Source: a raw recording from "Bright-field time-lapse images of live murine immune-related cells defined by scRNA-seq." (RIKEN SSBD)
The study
Single live mouse cells were filmed in bright field, then isolated with an automated cell picker and profiled by single-cell RNA sequencing, which gave each cell its type. One set covers three cell lines (T cell, leukemia, hematopoietic progenitor); the other covers primary blood CD4+ T, CD8+ T and B cells.

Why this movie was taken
It is one of many single-cell recordings, collected so that each cell's label-free images can be paired with its sequencing-defined type; it was not chosen for a particular event. It shows one cell assigned to the T cell line, apparently imaged in a mixture of the three lines (inferred from the file name). Greyscale transmitted light, Nikon Ti2-E, 20x objective, one focal plane; there is no fluorescent marker, and brightness depends on optical contrast and focus. 30 frames, 1 min apart, 0 to 29 min. The field is a 32 x 32 µm crop, enlarged 4x to 0.08 µm per pixel, so fine detail is interpolated. The crop appears re-centred on the cell in each frame (inferred), so travel cannot be read. No treatment is recorded; medium, temperature and substrate are unknown.

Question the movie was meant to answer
What do the outline, size, surface and internal texture of this cell look like in bright field, and do they change over 29 min?

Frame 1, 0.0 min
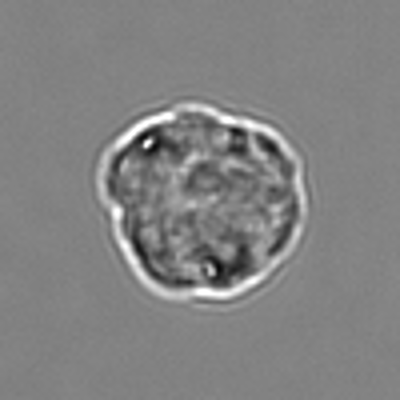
This is a single mouse T-lineage cell, and its outline is set by a thin actomyosin cortex pulling on the plasma membrane against cytoplasmic pressure. In other lymphocytes, a large nucleus fills most of the cell, leaving a narrow rim of cytoplasm for mitochondria, vesicles and lipid droplets. Where the cortex weakens or detaches, pressure can push out a bleb; where actin polymerises, the edge can ruffle or protrude. Cycling line cells are generally larger than resting blood T cells. The recording asks how much of this shows without a label, and whether it changes over 29 minutes, so that appearance can be paired with sequencing-defined identity.

At the start, the cell is intact and roughly round, about 16 µm across, a size that fits a growing, cycling cell. It is not polarised: there is no leading edge or trailing uropod. Its margin is scalloped into broad, shallow lobes meeting at small notches, suggesting uneven cortical tension or low blebs, though one frame cannot show whether they move. Two compact, strongly refracting granules lie near the periphery on opposite sides, probably lipid droplets or vesicles. The mottled centre probably includes the nucleus, but no nuclear envelope can be traced with confidence, and neither condensed chromosomes nor a cleavage furrow is evident.

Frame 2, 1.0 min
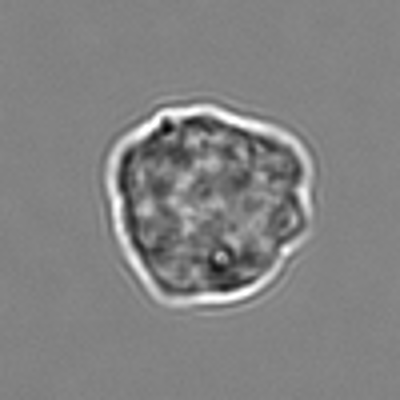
The cell's cortex is dynamic: within one minute the T-lineage cell has remodelled its margin, while staying about 16 µm across. The lobes noted earlier are therefore not a fixed contour. The deep notch on one flank has nearly smoothed out, and the opposite flank now carries a small angular bulge, about 4 to 5 µm wide, bounded by indentations. This fits local changes in actomyosin tension, with the bulge probably either a low bleb or an actin-driven ruffle; one-minute sampling does not show how it formed. Rolling of a loosely attached cell could also have brought a different profile into view.

The lower granule persists but lies slightly farther from the membrane. The other no longer appears as a bright point; a dark spot at the nearby margin may be the same granule at another depth, so its loss cannot be inferred. The interior mottling is also rearranged, through organelle movement, rotation or focus. No sustained polarity is established.

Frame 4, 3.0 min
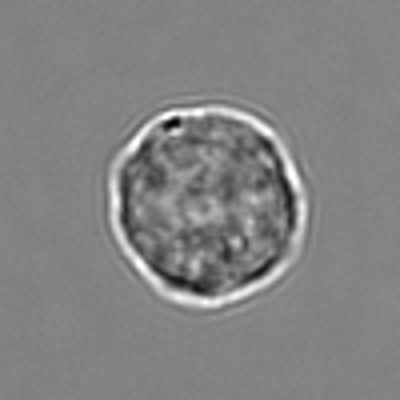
The cell's cortex draws its contour into a smoother, nearly circular profile, as expected when surface tension becomes more even around the cell. The angular bulge on the flank is already reduced to a blunt corner at 2 min and is gone by 3 min, while the other lobes flatten into shallow facets. In other cells, blebs retract over a minute or two as actin reassembles beneath the membrane and myosin II contracts it [PMC4632591]. That timing fits, but a collapsing ruffle or rolling would look similar. The cell remains about 16 µm across, with no sign of marked swelling or shrinkage, and nothing marks this as mitotic rounding.

The lower granule travels about 2 µm, mostly around the centre toward the flank that had bulged rather than inward, and loses contrast, probably moving through the cytoplasm and out of focus. The opposite peripheral granule barely shifts and now shows paired dark and bright contrast, supporting its persistence. Their unequal motion argues against simple in-plane spinning, though not out-of-plane rolling.

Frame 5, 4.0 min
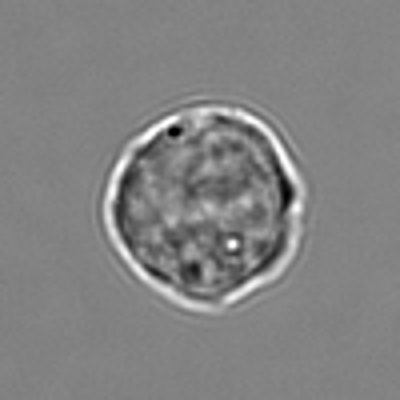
The cell's cortex departs from its smooth profile again within a minute, so the near-circular shape at 3 min was a passing state. One flank now rises to a low, blunt peak bordered by a shallow notch, and the margin is also slightly angled at the lower pole. A dark wedge beneath the peak may be organelle-poor cytoplasm filling a small bleb, although a ruffle or tilted membrane fold could give similar contrast. The cell is still about 16 µm across, so these changes look local, with no lasting front or rear.

The lower granule regains its sharp, bright contrast after moving only about 0.5 µm, which supports the earlier reading that it had shifted in depth or focus rather than dissolved. The peripheral granule becomes a compact dark spot, also displaced by about 0.5 µm. If the two are similar bodies, their opposite contrast probably places them at different depths. The surrounding mottling rearranges too, but organelle movement cannot be separated from slight rolling.

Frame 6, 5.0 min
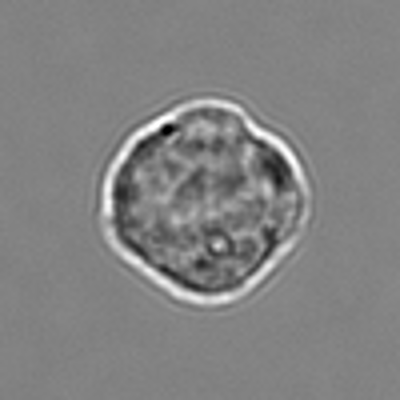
The cell's cortex now deforms at several sites at once, replacing the single blunt peak with broader lobes and giving the cell a rounded-diamond outline. A dome about 6 µm wide rises at the upper pole, set off by a new notch on one shoulder, while the margins toward the lower pole straighten. The earlier peak has broadened into a lobe with a thinner-looking edge and a pale interior; a dark line just inside could be old cortex left behind as membrane detached, favouring a low bleb, though a fold or ruffle remains possible. The upper dome instead contains mottled cytoplasm, so it may be the cell body squeezed outward by tension elsewhere. With the diameter still near 16 µm, redistribution of contents is likelier than swelling.

The lower granule shifts about 1 µm and fades into a ringed spot, consistent with another change in depth. The peripheral granule stays beside the membrane, so the two again move unequally. No lasting front or rear is established.

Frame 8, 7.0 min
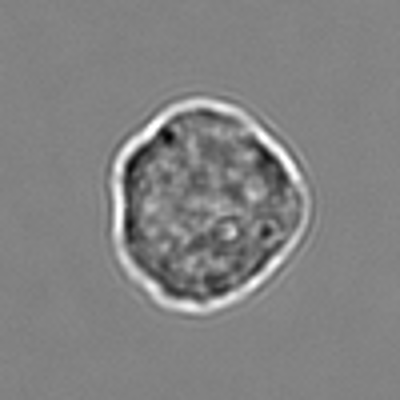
The T-lineage cell's cortex sharpens and then relaxes the upper dome. At 6 min indentations on both shoulders narrow its base to about 6 µm; by 7 min one notch has opened into a gentle slope while the other persists. Tight actomyosin at the shoulders could have squeezed mottled cytoplasm upward before easing, although rolling could also alter this profile. The cell stays about 16 µm across, and the opposite flank straightens while the neighbouring flank forms a blunt corner, so deformation continues without a stable front or rear.

The lower granule moves over 1 µm inward by 6 min, then only about 0.5 µm, its ring sharpening and fading as depth probably changes. The peripheral granule remains near the persistent notch. Part of the dark line I suggested was old cortex now resolves into a compact, ringed spot, probably another granule or vesicle, which weakens the bleb evidence there.

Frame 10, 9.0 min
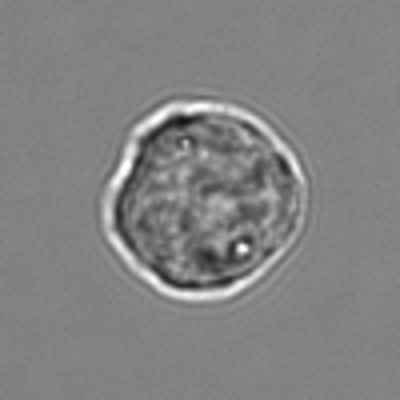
The T-lineage cell's cortex makes and erases another sharp deformation. By 8 min the long-lived shoulder notch has smoothed out, while the opposite shoulder, whose own notch had opened a minute earlier, again develops an angular corner above a tight indentation. By 9 min that corner is gone, leaving a rounder upper pole. The flank that had straightened at 7 min now dips into a shallow hollow, and this flattest stretch has crept about 15 degrees per minute around the margin toward the upper pole. Probably contractile actomyosin pinched the shoulder and then relaxed, though a fold or rolling could look alike. The cell's long axis shortens by roughly 0.5 µm to about 16 µm as its width grows slightly, so this is rounding without clear volume loss.

The lower granule moves about 1 µm per minute back toward the membrane and brightens strongly. The peripheral granule moves inward at a similar rate and turns from dark to bright, so both probably changed depth. The ringed spot approaches the lower granule at 8 min, against those two granules' drift, and cannot be picked out at 9 min. Such opposing motion fits rolling, with bodies at different depths, or independent transport; fusion cannot be inferred.

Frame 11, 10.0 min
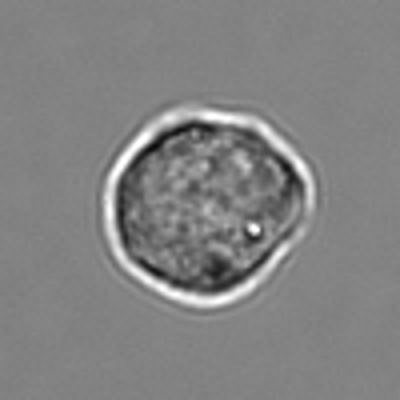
The T-lineage cell's cortex evens out one flank while letting the opposite flank bulge. The shallow hollow seen a minute ago has filled into a smooth arc. Across the cell, beside the lower granule, a broad lobe about 8 µm wide now stands out above a fresh indentation, stretching that axis by about 0.5 µm. Probably the cortex is locally softer here and pressure pushes cytoplasm outward. A pale, texture-poor edge inside the lobe would suit a low bleb, but a ruffle or rolling remains possible.

Both granules reverse their recent drift and move toward the upper pole: the lower one travels about 2 µm, staying bright, and a faint spot close beneath the upper membrane is probably the peripheral granule, displaced over 1 µm. The dark patch near the lower pole hardly follows. This shared reversal suggests rocking of the cell or its contents rather than steady rolling in one direction. The finer mottling may partly reflect a focus shift.

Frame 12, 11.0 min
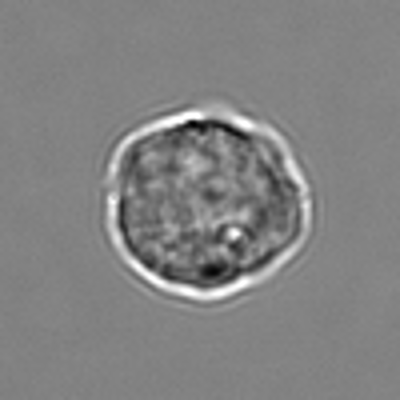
The T-lineage cell shifts its whole pattern of bulges around the margin, by about 20 degrees in one minute. The flank lobe blends into a faceted contour, the sharp indentation below it becomes a broad flat stretch nearer the lower pole, and a shallow notch appears on the opposite flank. Slight turning of the cell could carry the outline this way, and a wave of cortical tension could look the same. Above the former lobe, a crescent up to about 2 µm wide now separates an inner dark line from the outer margin, where the dark rim hugged the edge a minute ago. This fits a low bleb, with membrane lifted off older cortex, but a ruffle or overlapping fold could look the same. The cell measures about 15.5 by 16 µm, a small difference that need not mean volume loss.

The bright granule moves about 1.7 µm, by about 20 degrees around the centre in the same sense as the outline and slightly inward, and stays bright. The dark patch at the lower pole shifts under 0.5 µm and sharpens. The contents therefore did not turn as one body, which fits separate transport or bodies at different depths during tilting. The peripheral granule can no longer be identified with confidence.

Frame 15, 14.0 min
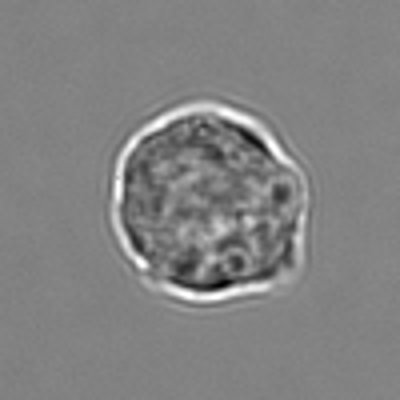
The T-lineage cell's cortex concentrates its deformation on the flank that bulged earlier, though without forming a stable front. The crescent there cannot be distinguished by 12 min, as the flank pushes out to a blunt point; by 13 min it is a rounded lobe, and by 14 min it has split into two corners with a straightened margin between them. The lower corner reaches furthest, about 0.7 µm beyond the margin of a minute ago, and its edge is pale and blurred, as a thin fold, ruffle or small bleb would be. The upper corner, about 4 to 5 µm wide, has a thin rim but holds a dark body present since 12 min, so organelle-containing cytoplasm has entered it. Pressure filling a weakly supported cortex, with tension flattening the margin between, could produce both, although rolling remains possible. The upper pole peaks and then rounds off, and the cell stays near 16 µm.

The bright granule moves about 1 µm toward the membrane, then 1.6 µm back inward, brightest at 13 min. By 14 min it has vanished or faded to a faint spot nearby, probably by changing depth. The ringed dark body near the lower pole matches a separate spot already there at 13 min.

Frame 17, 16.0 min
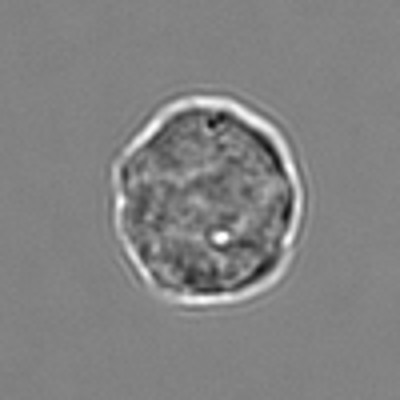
The T-lineage cell's cortex retracts the flank lobe while a new bulge forms at the upper pole. By 15 min the flank's two corners have merged into one blunt point, and by 16 min this is a smooth arc. Meanwhile the upper pole rises into a pale cap, about 7 µm wide and 3 µm deep, with a dark band across its base. By 16 min the band is gone, mottled cytoplasm fills the cap and the cell is nearly 17 µm long. This would suit a bleb whose old cortex breaks down as cytoplasm enters, but the band could be an organelle layer or a fold. A new corner and notch on the opposite flank show that no lasting front has formed.

The bright granule reappears at 15 min and intensifies by 16 min, supporting a depth change rather than loss. The lobe's dark body fades as the lobe retracts, while a paired dark spot sharpens beneath the upper membrane, possibly the peripheral granule. Slight rolling could contribute throughout.

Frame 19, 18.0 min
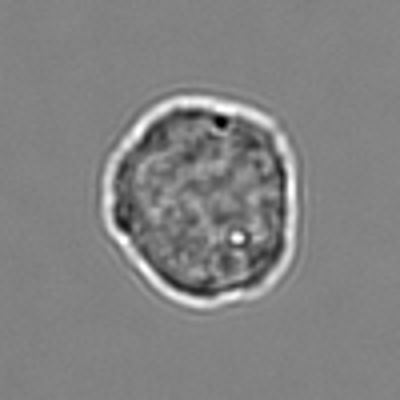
The T-lineage cell swings its long axis by nearly 20 degrees while staying elongated, about 17 by 15 µm. By 17 min the corner and notch on the flank opposite the earlier lobe have smoothed out and both lower flanks have drawn in, leaving a blunt tip and a neighbouring corner at the narrowed lower pole. By 18 min a broad lobe overhangs an indentation on that opposite flank, the earlier lobe's flank has straightened above a filled-out lower flank, and the tip has rounded off. Local rises and falls in cortical tension, with pressure redistributing cytoplasm, could reshape the margin this way. Part of the change is probably a small turn, because both granules and the finer mottling shift the same way around the centre by about 6 to 8 degrees between 17 and 18 min. The lobe contains dark, textured material, so any bleb there is already filled. A pale arc just inside it might be the nuclear edge, but this is uncertain.

The bright granule dims slightly, then sharpens, moving about 1.5 µm toward the straightened flank. The paired upper spot becomes one compact dark body beside the membrane, supporting a persistent peripheral granule, possibly two overlapping bodies.

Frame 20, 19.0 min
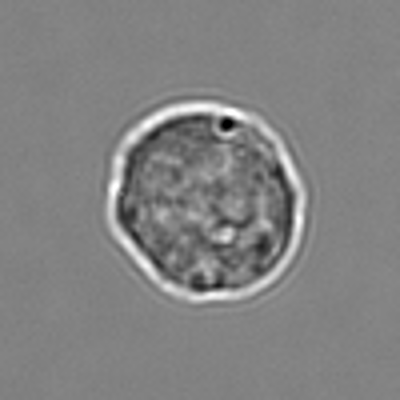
The T-lineage cell's cortex draws the elongated body back to a nearly round profile, about 16 by 16 µm. The long axis has shortened by roughly 1 µm while the short axis widened slightly, so this is redistribution of contents with no clear volume loss. The lobe has flattened and the indentation beneath it has opened into a straight margin, while the opposite flank, straight a minute ago, pushes out to a blunt corner. Probably tension evened out where the lobe stood and eased across the cell, though slight rolling could contribute. The bulge still has no lasting site.

The bright granule moves about 1.2 µm inward, dims and broadens, probably leaving focus. The peripheral granule shifts only about 0.5 µm and sharpens into a single dark body with a pale ring, making the earlier suggestion of two overlapping bodies less likely. The pale arc I tentatively called the nuclear edge survives only as a short streak, so that reading is weakened.

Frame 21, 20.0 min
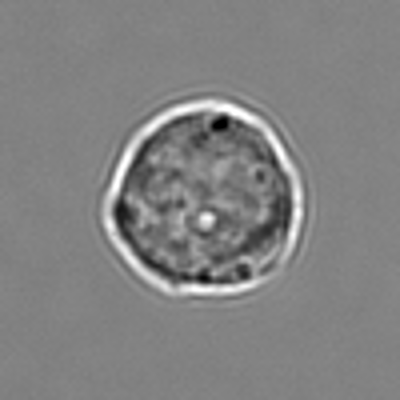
The T-lineage cell's cortex shifts its deformation back across the body: the recent blunt corner relaxes into a gentler arc, while the opposite flank, where the lobe had flattened, rises again to a blunt peak. A small notch cuts the margin near the lower pole, which flattens. The cell stays about 16 µm across, so local tension is probably redistributing cytoplasm, with rolling still possible.

Between the relaxed corner and lower pole, a dark oblique band now lies up to about 3 µm inside a paler crescent with a faint, doubled rim. This resembles old cortex beneath a lifted membrane, but the margin does not bulge outward and the crescent holds a compact dark body, so an overlapping fold or tilted edge is at least as likely.

The bright granule moves nearly 2 µm inward and becomes a sharp, ringed point, supporting refocusing at 19 min rather than loss. The peripheral granule barely moves, again arguing against simple in-plane spinning.

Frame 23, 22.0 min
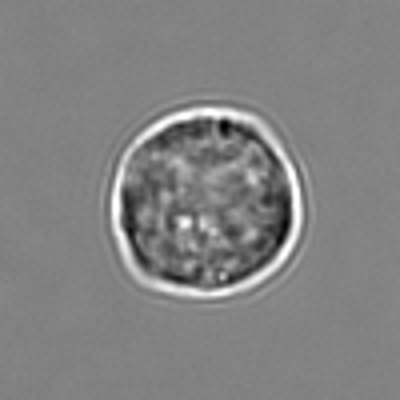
The T-lineage cell's cortex flattens its recent blunt peak and draws the body into a compact, rounder profile, about 15 to 15.5 µm across. At 21 min the margin is still faceted, with a low upper peak and a corner beside the lower pole; by 22 min both have softened, leaving a shallow hollow on the former peak's flank. Tension has probably evened out, and the slightly smaller profile need not mean volume loss.

The oblique band and pale crescent are gone by 21 min, replaced by mottled cytoplasm. Cytoplasm refilling a bleb could do this, but with no outward bulge before it, a transient fold or tilt remains at least as likely.

The bright granule moves about 1.5 µm and looks elongated at 21 min. By 22 min a bright spot lies about 0.5 µm further on, with fainter spots beside it. Overlapping bodies may have separated, or others entered focus; splitting cannot be inferred. The peripheral granule shifts under 0.5 µm, so rigid in-plane rotation remains unlikely.

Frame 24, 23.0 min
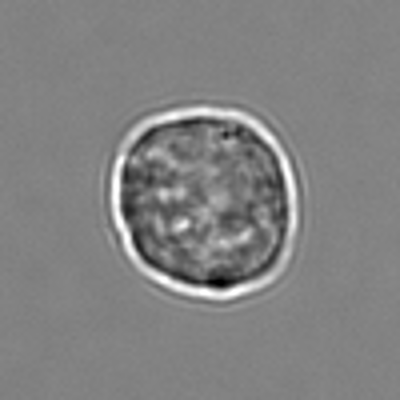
The T-lineage cell leaves its rounded state and stretches slightly along one axis, to about 15.7 by 14 µm. A lower flank fills out by about 0.6 µm and the upper flank across from it by about 0.5 µm, while the flanks between them draw in by 0.3 to 0.4 µm. Higher cortical tension on the two narrowed sides could squeeze cytoplasm toward both ends, with no clear volume change and no lasting front. The hollow beside the upper pole and the corner next to the lower pole smooth away, and a small point forms at the lower pole itself. A compact dark body, about 2 µm wide, now lies directly beneath the point, close to where a bright granule sat a minute ago. It may be the same granule at another depth, pressed against the membrane, but a small fold could also darken this spot.

The peripheral granule moves only about 0.7 µm inward and now appears as two small dark spots. This revives the two-body reading I had judged less likely at 19 min. The bright granule hardly shifts but dims and elongates, while the fainter spots beside it disappear and others become visible elsewhere, so some organelles moved or changed depth within the minute.

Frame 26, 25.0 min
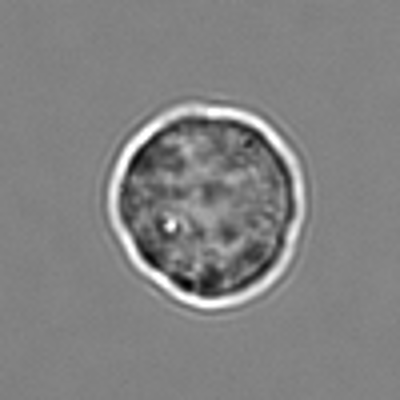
The T-lineage cell keeps the flank bulge it had at 23 min while the layer beneath its edge changes. At 24 min the bulge, between the lower pole and the neighbouring flank, reaches no further out, yet its edge turns pale, with a thin rim and no dark line beneath. By 25 min it is about 10 µm wide, lies nearer the lower pole between two shallow notches, and holds dark material, with a dark line again under the membrane. Cortex detaching and then reforming could cause this, but without fresh outward growth a tilted edge or changed depth fits at least as well. T-cell blebs seen when Arp2/3 is reduced are about 3 µm wide and rise and retract within a minute [PMC7028084], so this lobe is broad and slow by comparison. The cell measures about 15.5 by 16 µm, within its earlier range, so swelling cannot be inferred.

Between 24 and 25 min the bright granule, peripheral granule and a dark flank patch all shift the same way around the centre, by roughly 10 to 20 degrees, and the finer mottling follows by about 15 degrees. A small turn of the cell or its contents is therefore likely here, and may have carried the bulge toward the lower pole. The bright granule sharpens from a ringed spot to a compact point, probably refocusing.

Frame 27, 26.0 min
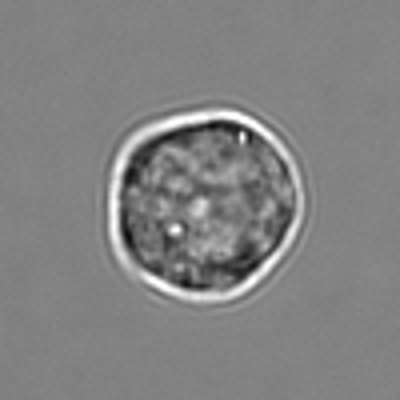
The T-lineage cell's cortex pulls in the flank lobe, straightening that lower flank and erasing both notches. The margin there moves inward by about 0.5 to 0.7 µm, while the lower flank on the other side of the pole fills out by about 0.5 µm, so contents are probably pushed across the cell. Contraction of cortical actomyosin would do this whether or not the lobe was a bleb, and tilt remains possible. Dark material has gathered into an oblique band inside the straightened margin, perhaps cytoplasm pushed back inward, though a fold could look similar. The opposite upper flank also flattens, while a blunt corner forms on the flank above the former lobe. The axis through the lobe shortens by about 1 µm, yet the longest diameter hardly changes because another axis takes over.

The bright and peripheral granules each move about 0.7 µm in the same sense around the centre, by roughly 5 to 10 degrees, now opposite to the turn of the previous minute, and the mottling shifts back only slightly. The dark patch near the retracted lobe does not follow. Slight turning back therefore probably combines with local displacement. The peripheral granule becomes a bright spot beside a dark one, so a depth change is likely and the two-body question stays open.

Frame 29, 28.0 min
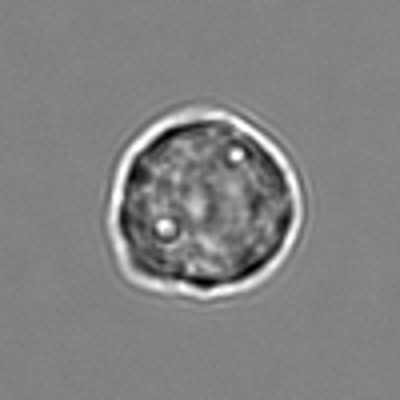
The T-lineage cell's cortex draws in the lower pole beside a flank that had already filled out. By 27 min the straightened upper flank has filled to an arc and a notch forms beside the lower pole; by 28 min the notch is deeper and the neighbouring flank stands beyond it as a low lobe about 6 µm wide. That flank has moved outward by only about 0.1 µm since 26 min, so the lobe is set off mainly by tension pulling in the pole next to it, though tilt could contribute. A small dark-backed point at the lower pole resembles that at 23 min, so pinching or folding can recur. The cell stays about 15 µm across.

The oblique band thins, then merges with the line beneath the membrane, so my idea of cytoplasm pushed inward looks less likely than a fold or cortex-linked layer.

Both granules turn one way around the centre by 27 min, with the mottling following by about 8 degrees, and partly back by 28 min, about 1 µm per step. The mottling does not turn back with them, so the return fits movement of the granules better than rocking of the whole cell. The peripheral granule also moves inward, changing from an irregular cluster to one ringed bright point like its partner. One refractile body changing depth now seems likelier than two.

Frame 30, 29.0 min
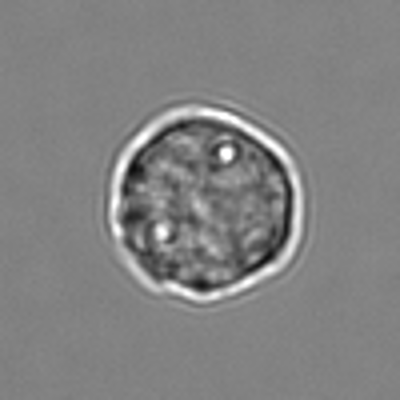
The T-lineage cell's cortex flattens the low lobe into a straight stretch about 6 µm long between two breaks in the rim. This stretch has a paler edge and little of the dark line that lay inside it a minute ago, so cortex there may be weakened or detached, though a tilted membrane would look similar. The lower-pole point persists and a corner sharpens on the opposite lower flank, while the dark line evens out around much of the remaining margin.

The upper granule moves about 0.8 µm around the centre as the one beside the straightened stretch moves 0.5 µm mostly outward. Both stay bright, and the mottling hardly turns, so their motion is at least partly their own.

Over 29 minutes the cell has kept a diameter of roughly 15 to 17 µm, its profile ending about 9% smaller in area, and formed no lasting front or rear. Its margin and texture changed continually, while two refractile granules usually remained recognisable. Uneven cortical tension probably explains much of this, with small turns of the cell or its contents adding to it; low blebs are possible but were not established, and rolling was never excluded. No division or loss of integrity was seen.

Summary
This T-lineage cell's outline reflects a balance between cytoplasmic pressure and a contractile actomyosin cortex, as known from other lymphocytes. Local changes in that balance would explain why its margin kept remodelling without building a lasting front or rear. Broad lobes at 0 min had flattened towards a circle by 3 min, then returned as a rounded-diamond outline around 5 to 7 min. One flank bulged at 10 to 14 min and retracted by 16 min as cytoplasm filled a cap at the upper pole, stretching the cell to nearly 17 µm. The cell rounded up by 19 min and was smoothest near 22 min and again at 27 min. Between these, it stretched slightly at 23 min as one lower flank bulged; the bulge paled at 24 min, darkened by 25 min and flattened by 26 min. At 29 min the margin was faceted again. Two refractile granules, probably lipid droplets or vesicles, moved throughout, and one alternated between dark and bright. Small turns of the cell or its contents accompanied some steps, rolling or tilting may have contributed to others, and no division or loss of integrity was seen.

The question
The movie answers the question partly. The cell is roughly round, about 15 to 17 µm across, with a shallowly lobed or faceted margin, mottled contents and usually one or two compact refractile granules. Its outline and texture clearly change within minutes: compare the scalloped edge at 0 min, the angular body at 7 min, the filled cap at 16 min, the smooth profile at 22 min and the facets at 29 min. Size changes little; the profile's area ends about 9% smaller, but one focal plane cannot give volume. Nor can it separate cortical activity from tilt, or trace the nucleus with confidence. One cell cannot show which features distinguish T-lineage cells: three other T-line cells in the set also stayed mostly rounded, but so did a progenitor-line cell, while one leukemia-line cell was elongated.

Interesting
1. The cell bulges at one flank at 23 min; the edge pales at 24 min without moving outward, darkens by 25 min and flattens by 26 min. This could mean cortical detachment and repair, but a tilted edge or a small turn fits at least as well. The lobe is also broader and slower than blebs measured in Arp3-depleted T cells, which are about 3 µm wide and last under a minute [PMC7028084]. I am confident that the margin deforms, but not that this is blebbing. Imaging every second or so with membrane and F-actin markers would distinguish blebs from ruffles. Myosin or ROCK inhibition should suppress blebs, whereas reducing Arp2/3 should remove ruffles and, in T cells, increase blebbing.

2. The peripheral granule is dark for most of the time it lies within about 1.5 µm of the margin and bright when it sits further in, at 9 min and 27 to 29 min, though it was also bright near the margin at 0 and 26 min. Its partner, always deeper inside, is bright or ringed throughout. They could be similar lipid droplets whose contrast follows their depth in a rounded cell, or the cell's edge may alter the light around them. I am fairly confident of the contrast pattern, but not of identity or continuous tracking. Neutral-lipid and lysosomal dyes with rapid z-stacks would test this.

3. The granules and mottling turn together by about 15 degrees from 24 to 25 min, slightly back by 26 min and forward again by 27 min; the granules then turn back while the mottling does not. The cell may rock on a weak attachment, or its contents may turn inside it, as whole nuclei with lipid droplets do in embryonic stem cells before mitosis [PMC6922317]. The frequent reversals favour rocking, but the last step favours movement of the granules alone. Confidence is low. Surface-bound beads imaged alongside a nuclear dye would separate these, and firmer adhesion should reduce rocking.

